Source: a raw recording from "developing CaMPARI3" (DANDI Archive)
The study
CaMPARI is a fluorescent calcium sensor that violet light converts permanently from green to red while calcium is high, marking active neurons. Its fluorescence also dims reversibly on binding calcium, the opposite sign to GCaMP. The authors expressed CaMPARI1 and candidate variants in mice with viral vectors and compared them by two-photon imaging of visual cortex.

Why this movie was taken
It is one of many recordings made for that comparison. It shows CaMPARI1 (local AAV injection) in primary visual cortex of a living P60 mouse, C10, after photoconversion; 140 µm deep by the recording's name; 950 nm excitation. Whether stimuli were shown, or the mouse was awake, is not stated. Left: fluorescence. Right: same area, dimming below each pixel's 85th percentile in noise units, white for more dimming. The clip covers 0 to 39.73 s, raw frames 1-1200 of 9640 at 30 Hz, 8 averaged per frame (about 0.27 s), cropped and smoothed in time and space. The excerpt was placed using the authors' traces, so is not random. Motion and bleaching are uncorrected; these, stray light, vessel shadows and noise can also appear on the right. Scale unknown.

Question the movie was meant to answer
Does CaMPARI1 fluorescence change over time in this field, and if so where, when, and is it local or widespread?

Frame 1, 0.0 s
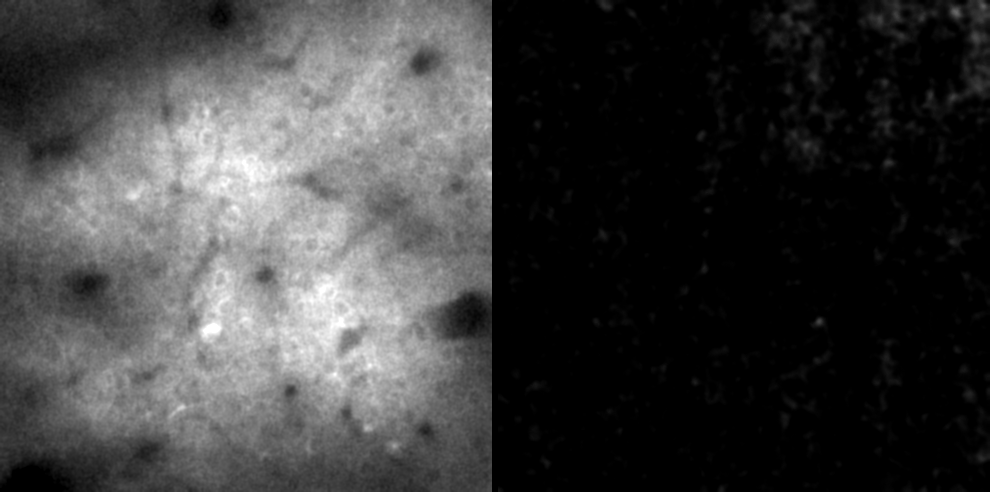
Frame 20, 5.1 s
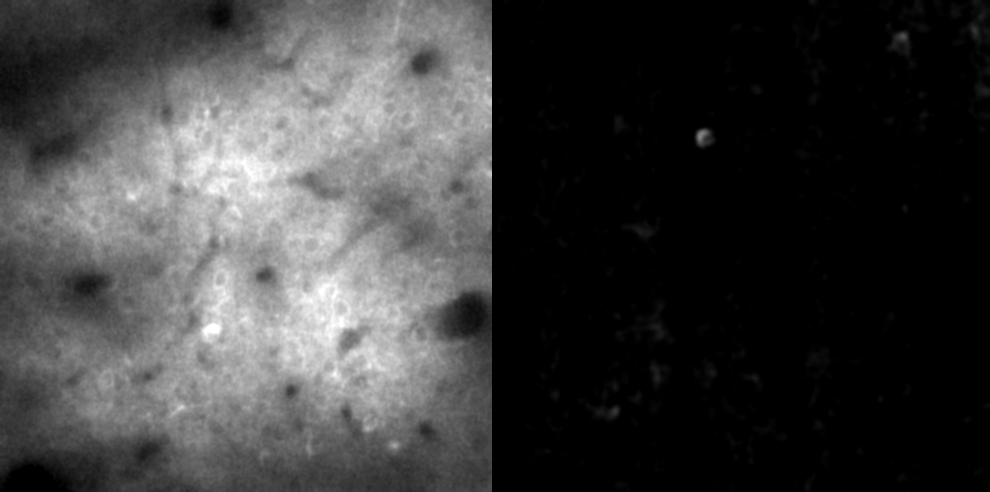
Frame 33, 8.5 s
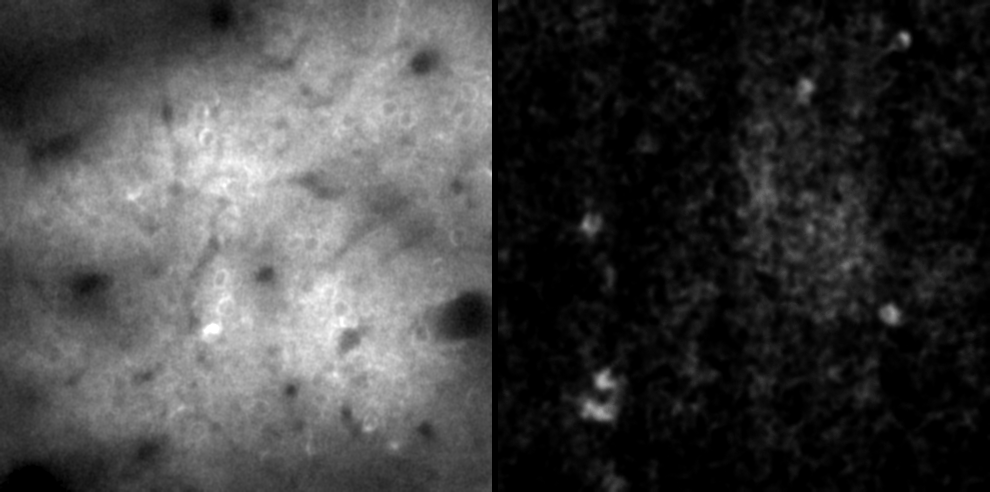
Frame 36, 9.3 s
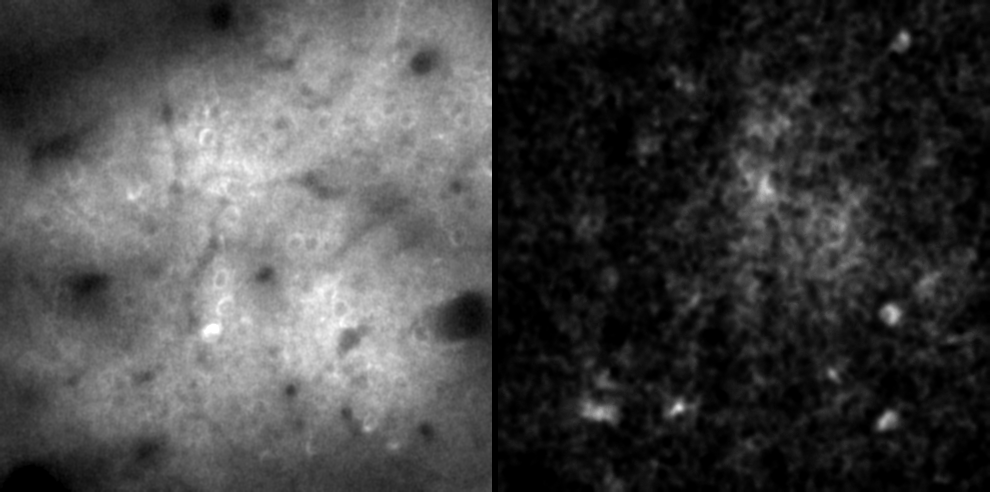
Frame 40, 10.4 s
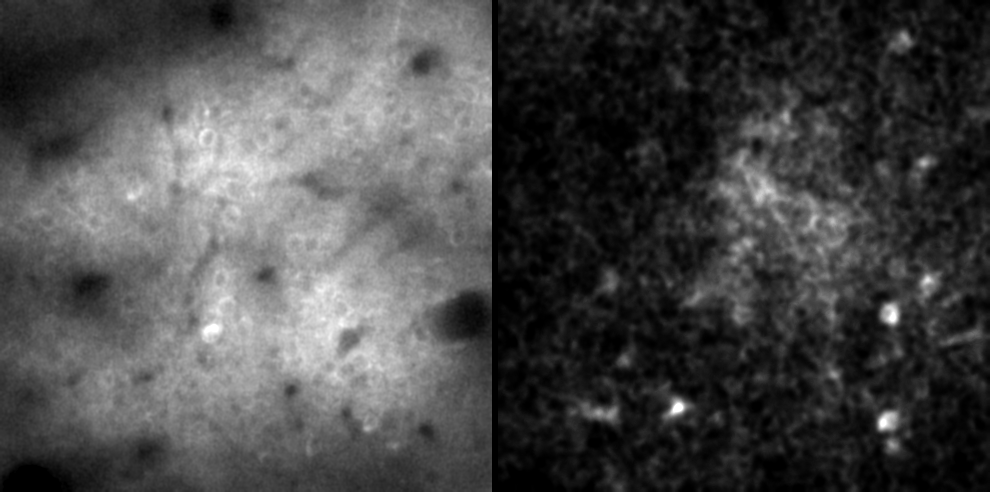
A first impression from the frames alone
The 12 s rhythm appears to start with the recording rather than run through it. Seen: field-wide minima fall near 11.5, 23.6 and 35.7 s by my measurements. Stepping back one cycle predicts a minimum just before frame 1, so 0 to 3 s should resemble the half-recovered state of 37 to 39 s. Instead, central tissue is near its bright level, no central patch is visible and no streaks border the large vessel. The clip begins at raw frame 1, so the first round has no visible predecessor. Inference: ongoing vasomotion or a spontaneous slow rhythm should already have been running, whereas a sequence triggered with acquisition, probably a stimulus, would begin this way. Bleaching could make early frames look brighter, and an irregular rhythm could skip a cycle.

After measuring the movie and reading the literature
A 12-second rhythm appears tied to recording start
In this movie the cortex dims about every 12 seconds with no sign of an earlier cycle at the start, and five other excerpts (six in all, three mice) dim at about the same times after recording began, so a timed event such as moving stripes shown to the mouse is more likely than a free-running brain or vessel rhythm.

Untested first: no stimulus or trigger log, no full traces, and only one of six clips contains the opening frame. The claim that the first cycle is missing therefore rests on one movie; the claim of locking rests on six clips from three mice.

CaMPARI1 dims when calcium binds, so a field dimming as a whole could reflect population activity, blood absorbing light, or an artefact. The reader's observation holds. Field minima lie at 11.6, 23.3 and 35.9 s. At the phase where the centre is later 6.6-6.8% down, the first three seconds are 2.0% down. Bleaching (0.04-0.07% per second), motion and focus are too small to explain it. The folded cycle recovers within about 2 s, so the strongest evidence is the first 1-1.5 s: 0.6% dimming against 3.4-3.9% later.

The stronger test is the dataset. On raw-frame clocks, 6 of 6 clips share a phase at 12.0 s (coherence 0.92; scanned p=0.003), as do 3 of 3 mice (p=0.019). At a fixed 12.0 s, the other five clips predict minima in this movie at 11.58, 23.58 and 35.58 s. All 17 testable cycles dim, 14 of 14 elsewhere, but in windows chosen after folding; the chance by random shift is 0.0022. In clip time coherence is only 0.18, so excerpting is not the cause. A free-running rhythm has no reason to agree with acquisition.

Several measurements pull the other way. Excluding mouse C10, the scanned p is 0.11. Free fits prefer 12.4-13.05 s in five clips and 11.25 s in one, and two clips fit 12 s weakly. Soma-like dips cluster by phase in only two of six movies. I therefore put acquisition locking at 0.85, not certainty.

The likely trigger is a visual sequence. A study with the same sensor and imaging settings used 4 s gratings and 4 or 8 s gray; 8 plus 4 gives the period. The fit is imperfect: the fall reaches 20% before 8 s in 11 of 18 cycles, and 9640 frames do not make a complete 12 s design. Gratings: 0.7, inferred.

What dims remains open. Neuropil responds to gratings across V1, but GFP also dims with gratings through blood absorption. Stray light is unlikely where dimming scales with brightness, in four of six movies.

The result is ordinary: probably an undocumented stimulus clock, useful for averaging and as a caution against calling the dimming spontaneous. Nothing biological is left as new beyond PMC9871923. No CaMPARI3 paper was found.

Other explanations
1. Free-running vasomotion or spontaneous slow rhythm. For: near the known 0.1 Hz vasomotion band (abstract); freely fitted periods vary 11.25-13.05 s; without C10 the scanned lock is not significant (p=0.11). Against: common phase in 6 of 6 clips and 3 of 3 mice, no earlier tail in 1 of 1. Probability 0.12.
2. Stimulus-evoked haemodynamic occlusion. For: plain GFP dims to gratings in V1; dark areas dim 3.8% in main. Against: adaptive vessel area hardly follows the field (r=-0.26), a weak measure. Compatible with triggering; about 0.45 that it contributes substantially; not separable here.
3. Periodic light leak or laser change. Against: dimming scales with brightness in 4 of 6 movies (r=0.72-0.86), intercept zero or negative, and is spatially structured. Weak in rec_15977366 and rec_15977351 (r=0.29, 0.23; the latter has a positive intercept). About 0.03.
4. Bleaching hiding a first tail. Slope too small; a fast first-second bleaching transient was not tested and would weaken the missing-tail point but not the cross-movie lock. About 0.05 for the tail.
5. Motion or focus. Shifts at or below about 0.12 px, dx r=-0.45. About 0.01.
6. An irregular rhythm that skipped a cycle: 17 of 17 testable cycles present. About 0.04.

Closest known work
PMC9871923 (opened in passages) is nearest: CaMPARI1 in mouse V1, AAV, 950 nm, 30 fps, 512x512; gratings in 8 directions for 4 s, 4 or 8 s gray, 5 repeats; cells dim during gratings. The Fig. 4A caption describes example cell traces. Differs: passages read show no field-wide neuropil trace or first-cycle phase; 5 repeats of 12 s exceed 9640 frames. That this dataset used that protocol is my inference. Left as new: only the apparent 12 s clock of these undocumented recordings, not a biological finding.
PMC12119086 (opened): GFP signal in V1 falls on gratings by haemodynamic occlusion; same sign, different fluorophore.
PMC5519560 (opened): V1 neuropil responds to gratings more reliably than somata, coherent over 200 um; different indicators.
PMC12285523 (not opened; abstract): vasomotion centred on 0.1 Hz, the main rival.

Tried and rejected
8, 10, 14 and 16 s: no strong cross-movie coherence (at or below 0.49 versus 0.92). Clip-time alignment: coherence 0.18, so choosing excerpts by their clearest dip does not by itself make the lock; it may favour high-amplitude stretches. Frame averaging (0.2-0.27 s), 0.4 s smoothing and the per-clip linear detrend cannot create a 12 s phase common to raw-frame time; edge smoothing could affect frame 1-2 only. Left panel used, so the right panel's 85th-percentile baseline is not involved. Local soma-like dips: clustering by phase in rec_15977328 (R=0.50, 31 events) and rec_15977368 (R=0.61, 9), weak in 4 of 6 (R 0.15-0.26), so no support from single cells. Fixed-threshold vessel area (r=-0.96) is confounded by dimming. A check had a phase-sign error and a failed fit; a check replaces it.

